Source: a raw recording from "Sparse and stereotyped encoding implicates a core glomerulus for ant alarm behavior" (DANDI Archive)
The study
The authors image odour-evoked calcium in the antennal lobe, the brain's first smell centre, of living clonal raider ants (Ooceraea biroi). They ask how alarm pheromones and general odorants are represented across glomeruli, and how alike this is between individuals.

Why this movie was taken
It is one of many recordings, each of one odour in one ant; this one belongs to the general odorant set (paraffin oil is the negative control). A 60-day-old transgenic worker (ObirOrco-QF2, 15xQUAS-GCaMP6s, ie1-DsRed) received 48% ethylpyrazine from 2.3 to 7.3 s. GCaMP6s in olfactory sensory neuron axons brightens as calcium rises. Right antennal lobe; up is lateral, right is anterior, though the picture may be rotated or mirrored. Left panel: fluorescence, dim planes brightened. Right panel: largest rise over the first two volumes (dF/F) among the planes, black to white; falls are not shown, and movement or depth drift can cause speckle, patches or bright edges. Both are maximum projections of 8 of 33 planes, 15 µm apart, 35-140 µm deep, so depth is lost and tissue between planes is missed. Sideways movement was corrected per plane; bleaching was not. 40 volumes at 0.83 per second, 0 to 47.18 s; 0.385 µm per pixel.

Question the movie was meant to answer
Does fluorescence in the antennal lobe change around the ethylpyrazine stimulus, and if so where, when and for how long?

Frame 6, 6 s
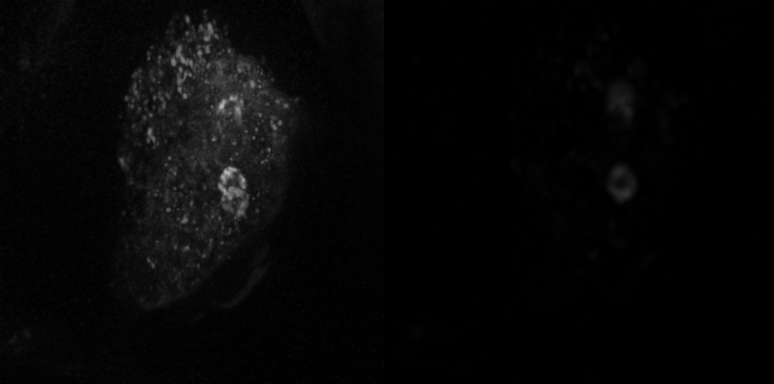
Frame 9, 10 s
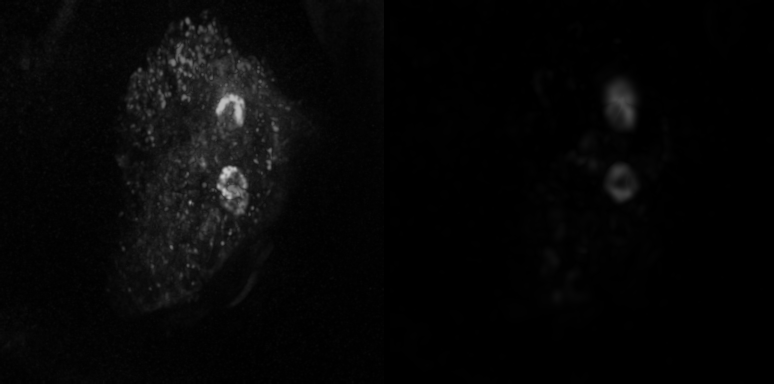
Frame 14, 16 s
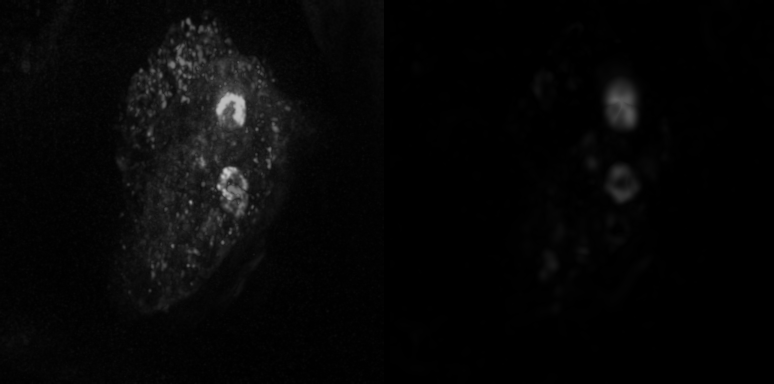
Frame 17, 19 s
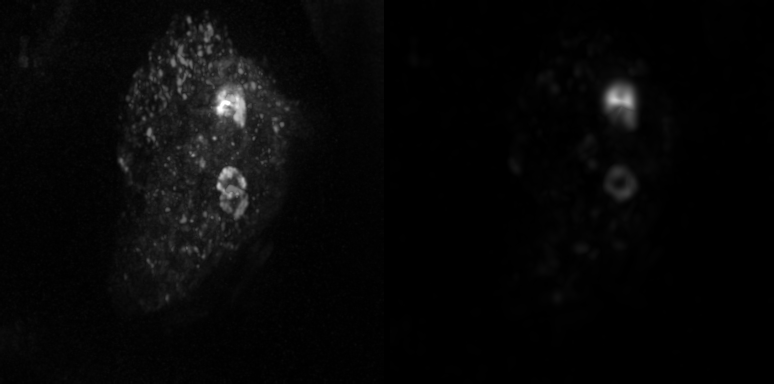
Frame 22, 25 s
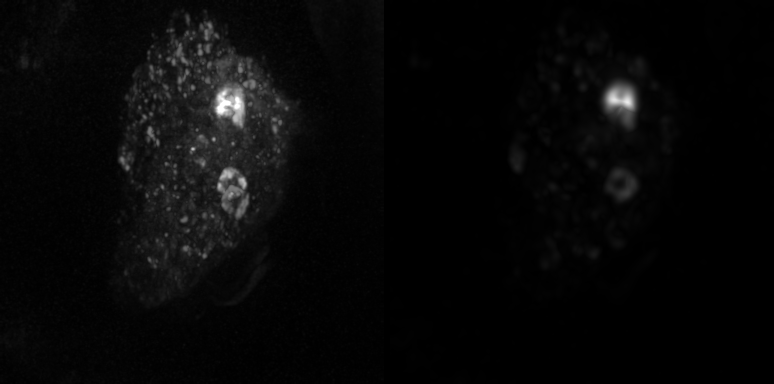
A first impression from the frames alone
One sensory population stays high and keeps gaining signal for tens of seconds after odour offset, while the other partly recovers. Seen: the later site brightens from 6 s, rises overall to about 40 s and is still at the top of the scale at 47 s. The first responder's ring fades from about 25 s onward. At 31 s, when the lobe is close to its early depth, the later site is still well above its 7 s level. Known: GCaMP6s decay alone takes seconds at most, so it cannot explain continued growth. Inferred: slow ligand unbinding, lingering pyrazine acting on a more sensitive receptor, sustained firing, or slow calcium removal. Depth drift inflates the growth, so persistence is the safer claim than the rise.

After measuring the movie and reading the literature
Ant smell signal outlasts ethylpyrazine by 40 seconds
In all four recordings examined (three ants), one spot in the ant's smell centre was still bright about 40 seconds after a five-second puff of ethylpyrazine, and in the one ant where a neighbouring earlier spot could be compared, that neighbour faded modestly.

What could not be tested comes first: no odour measurement, spike recording, lower dose, paraffin-oil movie or full 33-plane registration was available, so the cause stays open.

Ethylpyrazine lights two places in this ant's antennal lobe: a glomerulus at the resting-bright pair, then a previously dark lateral-anterior one. The first reader said the later one stays high and keeps gaining signal while the first partly recovers. Persistence holds in 4 of 4 ethylpyrazine trials from three ants. The contrast holds in 2 of 2 testable trials, but from one ant. Growth to 40 s does not hold up.

The lobe drifts in depth, and only 8 of 33 planes are projected, so different slices of the glomerulus pass through the picture: a horseshoe becomes an H. The horseshoe also sits on a flat ceiling at grey 188 from frame 8, and later parts clip at white. The maximum projection and clipping could create late growth or hide decay.

I therefore compared frames whose surrounding tissue matches. Frames 7, 8, 16 and 27 match each other, and 27 also matches the baseline (r 0.82). There the later glomerulus goes 126, 152, 372, 320% dF/F: a gain until about 18 s, 11 s after the odour ends, then a 14% slip by 31 s. The first responder slips 21% over that last interval, so this movie alone barely separates the two.

Using every matched pair and only unclipped pixels, the later site keeps x1.24 and the first x0.81; in the same ant's repeat, x1.06 and x0.66. Those pixels lie mainly on the rim and may carry glow from clipped cores. In two other ants the spot at a similar position gives x1.43 and x0.87; the second peaks near 20 s and loses about 30%, against continued gain. The first of these jumped in depth before onset. That all are the same glomerulus is inferred from position. An alarm-pheromone response measured identically falls to x0.32, so the method sees decay and the indicator can follow it.

The simplest untested cause is residue of a very strong odour acting on a sensitive receptor; slow unbinding, sustained firing and slow calcium removal remain.

In the same ant's isopropanol trial the site is already bright in frame 1. Carry-over is possible, but trial order is unknown and depth matching poor.

The source paper could not be opened. Its companion says ethylpyrazine activates none of the six glomeruli it traces. The nearest known result opened, PMC5960692, already shows prolonged, odour- and glomerulus-specific calcium in fly sensory axons. What is left is an ant instance, lasting about 40 s.

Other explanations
1. Depth drift carries a glomerulus into the sampled planes. Explains much of the f30-40 growth: 75%. Explains all persistence: about 5%. For: texture change and H shape; in the same-ant isopropanol movie the site goes from 173 to 255 (linearised p90) from f26 to f33 as the lobe drifts. Against: stimulus-locked onset; f27 matches baseline at r 0.82 yet is at 320%; repeats.

2. Clipping hides a decay common to both sites. About 20%. For: ceilings at 188 and 255; small difference between sites from f16 to f27. Against: unclipped pixels keep the contrast in both trials of this ant (x1.24 vs 0.81; x1.06 vs 0.66). Glow from clipped cores weakens that.

3. Lingering odour with receptors of different sensitivity. About 50% as cause. For: very strong stimulus, neighbour also incompletely recovered. No odour measurement.

4. Slow receptor unbinding, sustained firing or slow calcium clearance in these neurons. About 35%. For: glomerulus-specific. No direct test.

5. GCaMP6s decay alone: under 3%. Indicator decay takes seconds (established knowledge) and a pheromone response in this line decays to x0.32.

6. Bleaching explains the first responder's fall: about 10%. Lobe background rises 27.9 to 30.6 grey, though drift confounds it.

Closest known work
PMC5960692 (opened), nearest: Drosophila ORN axon calcium classified on/off/prolonged; median 27% prolonged, dependent on odour and glomerulus, though most positive responses reached baseline within the 20 s recording. Same: odour-specific calcium in ORN axons outlasting odour. Differs: fly, 10 s stimuli, shorter recording.
PMC5696509 (opened): Drosophila OSN calcium at the antenna; slow responses generally not back to baseline within 15 s after 1 s pulses, specific to odorant-OSN pairs; binding and release rates discussed. Differs: fly, antenna.
PMC9028461 (opened): review; OBP83a/b mutants deactivate slowly, OBP28a mutants prolong responses. Lead only.
PMC11265976 (opened): companion ant paper; slower 3-hexanone decline with age. Same line, other odour and glomerulus.
PMC4177743 (abstract only): SNMP1 and rapid termination of pheromone activity. Lead only.
'Supersustained' and 'ultra-prolonged' responses recalled from memory were searched for and not found; not used as evidence.
Left as new: only the ant, ethylpyrazine, one glomerulus, and a duration of about 40 s.

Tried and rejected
Rise to 40 s: rejected as unmeasurable (no depth-matched early partner; clipping). Automatic site picking in the isopropanol movie landed on the wrong place; replaced by a hand-set box. Whole-lobe matching between movies too weak (r at most 0.53). The first-responder ROI in rec_15991539 was not a responder and is not used. Looking for a second responder in the other ants gave one in rec_15991539 that falls from about 80% to 18%, which would fit the contrast, but it was chosen after the fact and not depth-matched, so it is not counted; in rec_15994608 the candidate appears with the depth jump at f5 and is discarded. In rec_15994608 only the course after f9 is used.

